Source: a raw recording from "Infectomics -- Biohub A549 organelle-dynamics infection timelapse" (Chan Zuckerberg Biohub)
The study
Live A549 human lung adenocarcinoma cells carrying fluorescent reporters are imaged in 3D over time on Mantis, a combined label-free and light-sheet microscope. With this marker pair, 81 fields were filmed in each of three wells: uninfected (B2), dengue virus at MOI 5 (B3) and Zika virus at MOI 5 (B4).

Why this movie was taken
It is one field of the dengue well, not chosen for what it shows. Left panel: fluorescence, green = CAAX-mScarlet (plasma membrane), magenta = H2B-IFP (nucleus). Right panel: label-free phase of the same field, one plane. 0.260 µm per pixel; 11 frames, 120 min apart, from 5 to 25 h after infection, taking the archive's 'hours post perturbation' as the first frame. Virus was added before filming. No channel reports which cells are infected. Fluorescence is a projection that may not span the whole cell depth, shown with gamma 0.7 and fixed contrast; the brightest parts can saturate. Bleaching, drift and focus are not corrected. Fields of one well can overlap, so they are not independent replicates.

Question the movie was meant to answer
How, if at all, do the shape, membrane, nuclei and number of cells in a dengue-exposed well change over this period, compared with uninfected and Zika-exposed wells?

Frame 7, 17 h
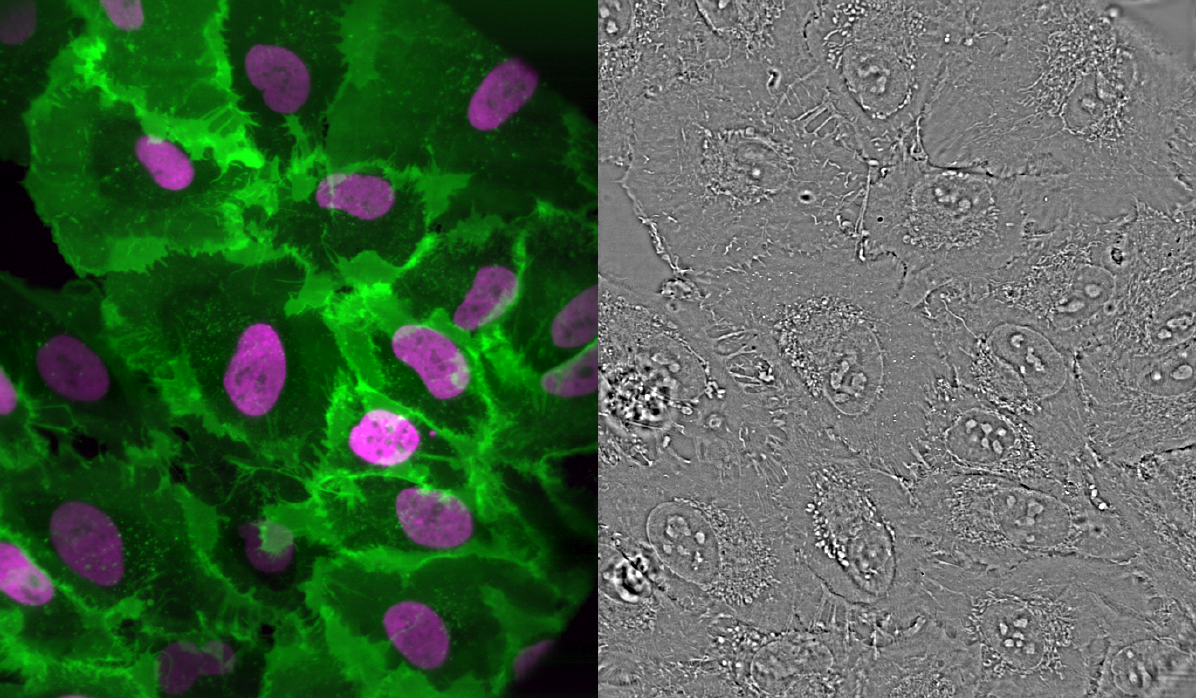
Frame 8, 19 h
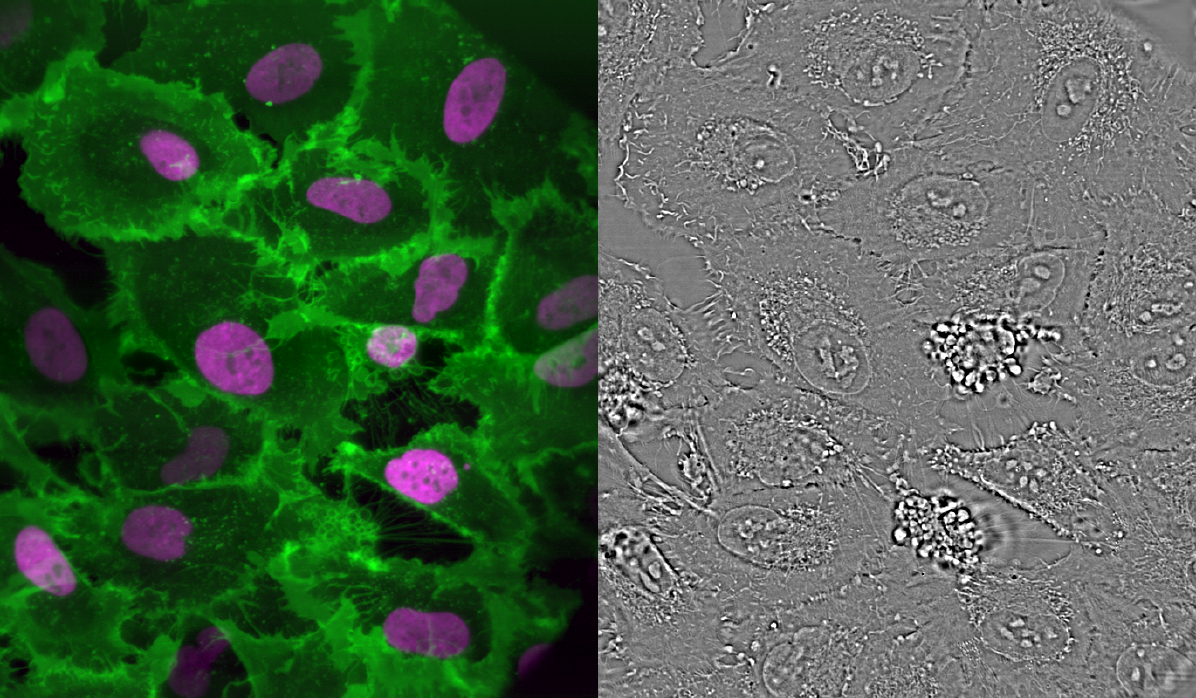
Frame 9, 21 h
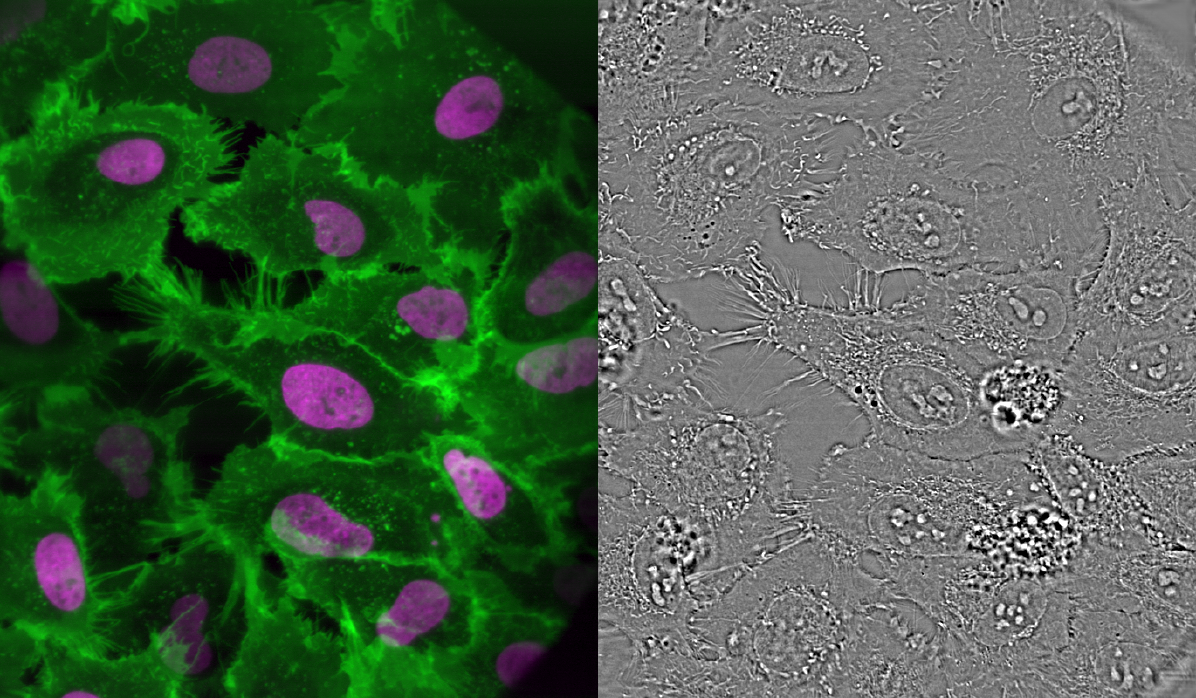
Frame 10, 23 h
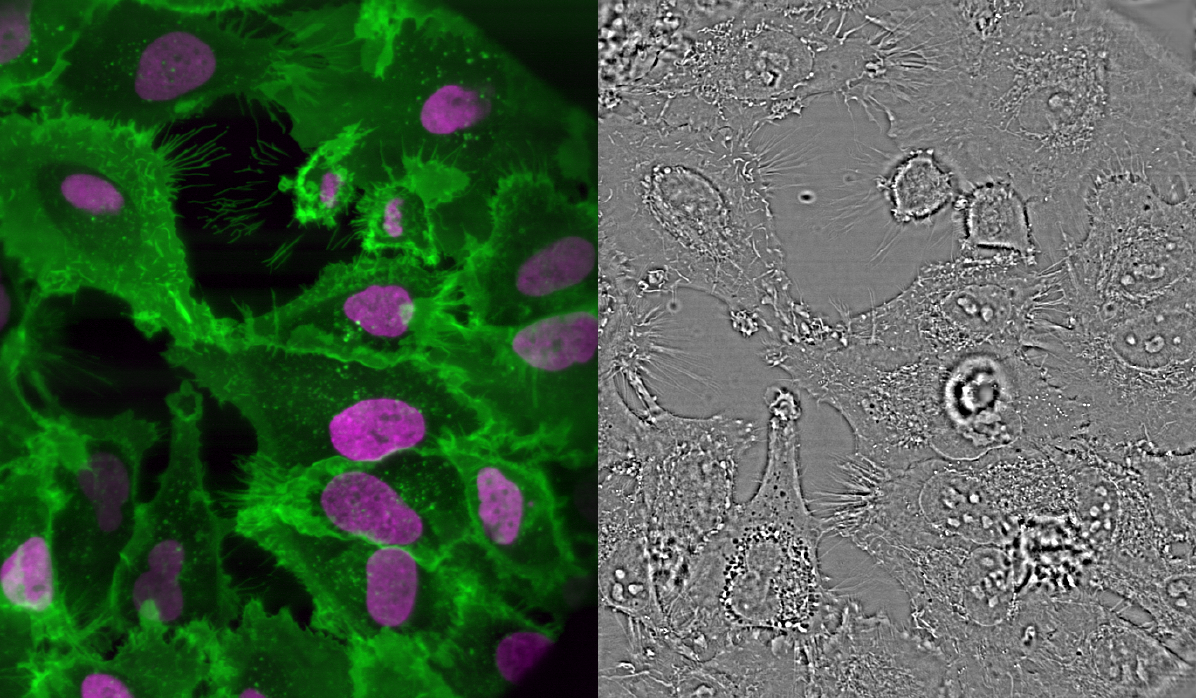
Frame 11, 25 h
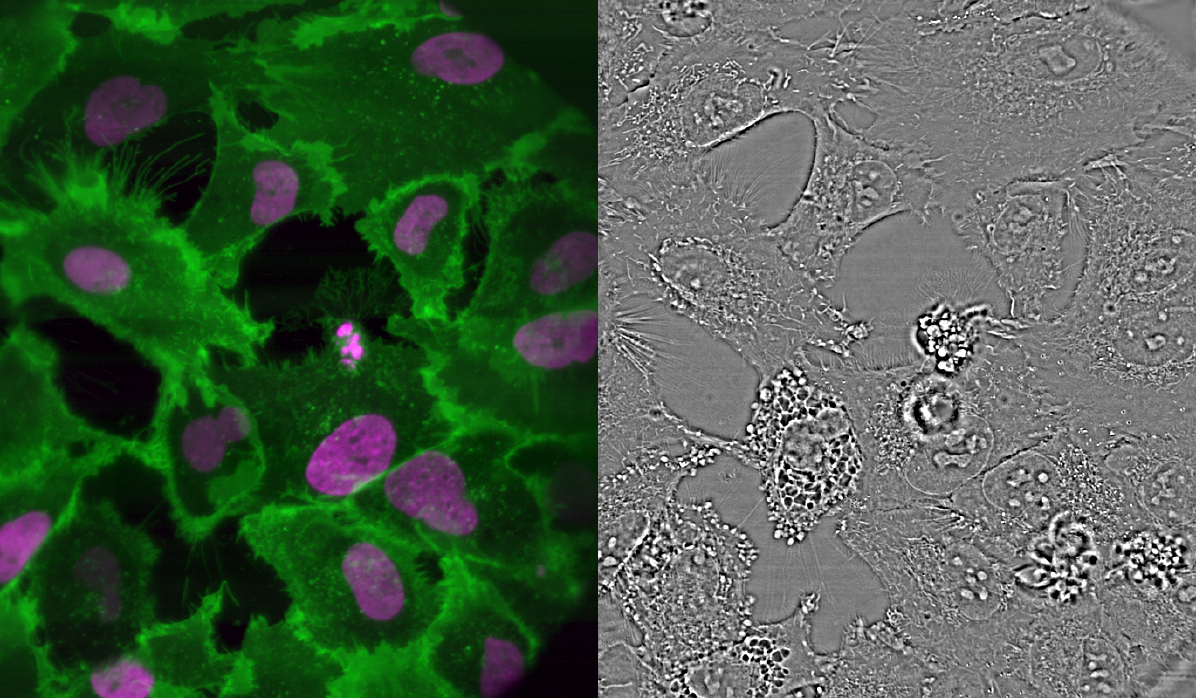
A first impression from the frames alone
Rapid vacuolation of a still motile, attached cell late in dengue exposure. Seen: at 23 h the cell has phase-dark round compartments up to about 2 µm. By 25 h slightly larger ones fill the cytoplasm around a lobed nucleus, although the cell has crawled about 40 µm and stays attached. A bottom cell looks similar. According to the earlier notes, another dengue field had such a cell, while three uninfected fields and one Zika field lacked this foam. Known: flavivirus replication remodels the ER, and paraptosis-like vacuolation has been described for Zika. Inference: this may be a cytopathic state in a subset of cells, driven by swollen ER or endosomes. The background does not mention it.

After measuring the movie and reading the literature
Attached dengue-exposed cells turn foamy within hours
In two of three dengue-exposed fields, three lung cells still attached at about 25 hours were packed with small bubbles, which in the two cells followed had filled them within two to four hours; neither of two uninfected fields showed this in the frames checked, but no test shows that these cells were infected.

First, what is missing. No channel shows which cells are infected, no label identifies the compartments, each condition is one well, and the movie ends at 25 h. Cause, organelle and fate are therefore untested. A numerical test for plasma-membrane reporter around the bubbles failed its own control.

What is seen: three attached cells in two of three dengue fields are packed with phase-dark bubbles at 25 h. In this movie a lobed-nucleus cell looks ordinary at 21 h, has a bubble collar at 23 h and is full at 25 h; a cell at the bottom edge is foamy at 25 h. In B3_000006 a flat cell goes from normal reticular cytoplasm at 23 h to full vacuolation at 25 h, with clefts against its nucleus. B3_004001 has no clear case. Two uninfected fields show none in the frames viewed, all of the late ones included. The Zika field has at least two cells with coarser clear spaces beside the nucleus, contrary to the first reader's note.

Measured dark fraction around the first cell rises 0.062, 0.148, 0.217, and maximum size at 25 h is 2.35 µm. But object count and median size before the foam match those at 23 h, so these alone prove nothing. An automatic density score also failed, confusing corpses with foam and missing true cases.

One of three cells moved far: its nucleus shifted 41 µm in the last interval. Its identity is likely rather than certain, and retraction toward an extended process is as possible as crawling. So "attached" holds and "motile" is partly inferred.

Could processing make this? Phase is one plane, and neighbours in the same plane are smooth, so the foam is not made by projection or display. One plane could hide foam elsewhere, in controls too. The fluorescence is a projection and could hide reporter-positive rims. Only six of 243 fields were examined, and this cell was picked because it was striking, so no frequency follows.

Best reading: virus-associated vacuolation of a few cells (about 70%), perhaps from dilated ER and nuclear envelope; swollen endosomes and non-viral stress remain open. The nearest work opened is a review describing ER-derived vacuolation and paraptosis-like death with Zika, supported in myoblasts and neural progenitors. A dengue ER-reporter paper had no matching terms, and the primary Zika paper could not be opened. What remains new is a similar appearance in three dengue-exposed A549 cells: a new case of a known kind.

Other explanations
1. Swollen endosomes, lysosomes or macropinosomes (methuosis-like). For: separate round swelling compartments; methuosis is described in KRAS-mutant A549 (abstract PMC9267113). Against: clefts against the nucleus, no CAAX rim by eye (weak). About 25-30%.

2. Generic stress, bystander cytokines, light dose, density or well effect, not infection of these cells. For: no infection label, one well per condition, other cells bleb and die nearby, 1 of 3 dengue fields negative. Against: 0 of 2 uninfected fields under the same imaging. About 25%.

3. Lipid droplets. Expected bright in this phase; these are dark with bright walls. The displayed phase looks high-pass, so index is inferred. About 5%.

4. Focus, reconstruction ringing or an overlying corpse. Corpses fool the detector (B3_004001, 21 h, score 24). Against: in the foamy cells nucleus, outline and vacuoles share one plane. Below 3%.

5. Wrong identity between 23 and 25 h: would remove the displacement and the growth in this cell, not the foam. About 10-15%.

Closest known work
NEAREST OPENED: PMC6971992 (passages), a review reporting that Monel et al. 2017 used time-lapse and electron microscopy to show extensive ER-derived vacuoles in Zika-infected cells, then paraptosis-like death. Same: vacuolation in living flavivirus-exposed cells. Differs: Zika, organelle identified. What is left as new: the same kind of look in dengue-exposed A549, 3 cells, organelle and infection unproven.
PMC5470047 (Monel 2017; tried, not in the collection): whether it tested dengue or A549 was not checked.
PMC7508361 (opened): Zika vacuolation, paraptosis-like, myoblasts, EM.
PMC9555206 (opened): Zika vacuoles in neural progenitors; its text names HeLa, fibroblasts and astrocytes for the earlier report.
PMC9640912 (opened for vacuole/swelling/dilation/death terms, no match): live ER reporter during dengue infection.
PMC8121593 (abstract only): dengue exposure vacuolates blood monocytic phagocytes, TNF-linked.
PMC13288479, PMC8265652 (abstracts only): Zika aggresomes/UPR in A549.

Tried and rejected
Dark-blob density as a score: main foam 25 objects within 60 px, both uninfected fields at most 10 in any frame, but it fires on blebbing corpses (24) and misses the B3_000006 foam (9) and Zika vacuoles (12-14). Not usable as a rate.
Shuffled scoring of its 54 crops: six picks, 3 main and 3 Zika, none uninfected; three more were looked up as doubtful (main, B3_000006, and one uninfected). I had already seen the movies, so this was not truly blind, and the clear B3_000006 cell was never offered.
CAAX rim, correlation and texture tests: positive control failed.
Size and number in a box: pre-foam frame gives the same median and count.
The first reader's notes: this Zika field does have vacuoles, of a coarser kind. Third uninfected and two dengue fields not opened (limit of five).
B2_007000 has an isolated pair of dark droplets at 17 h, not foam.

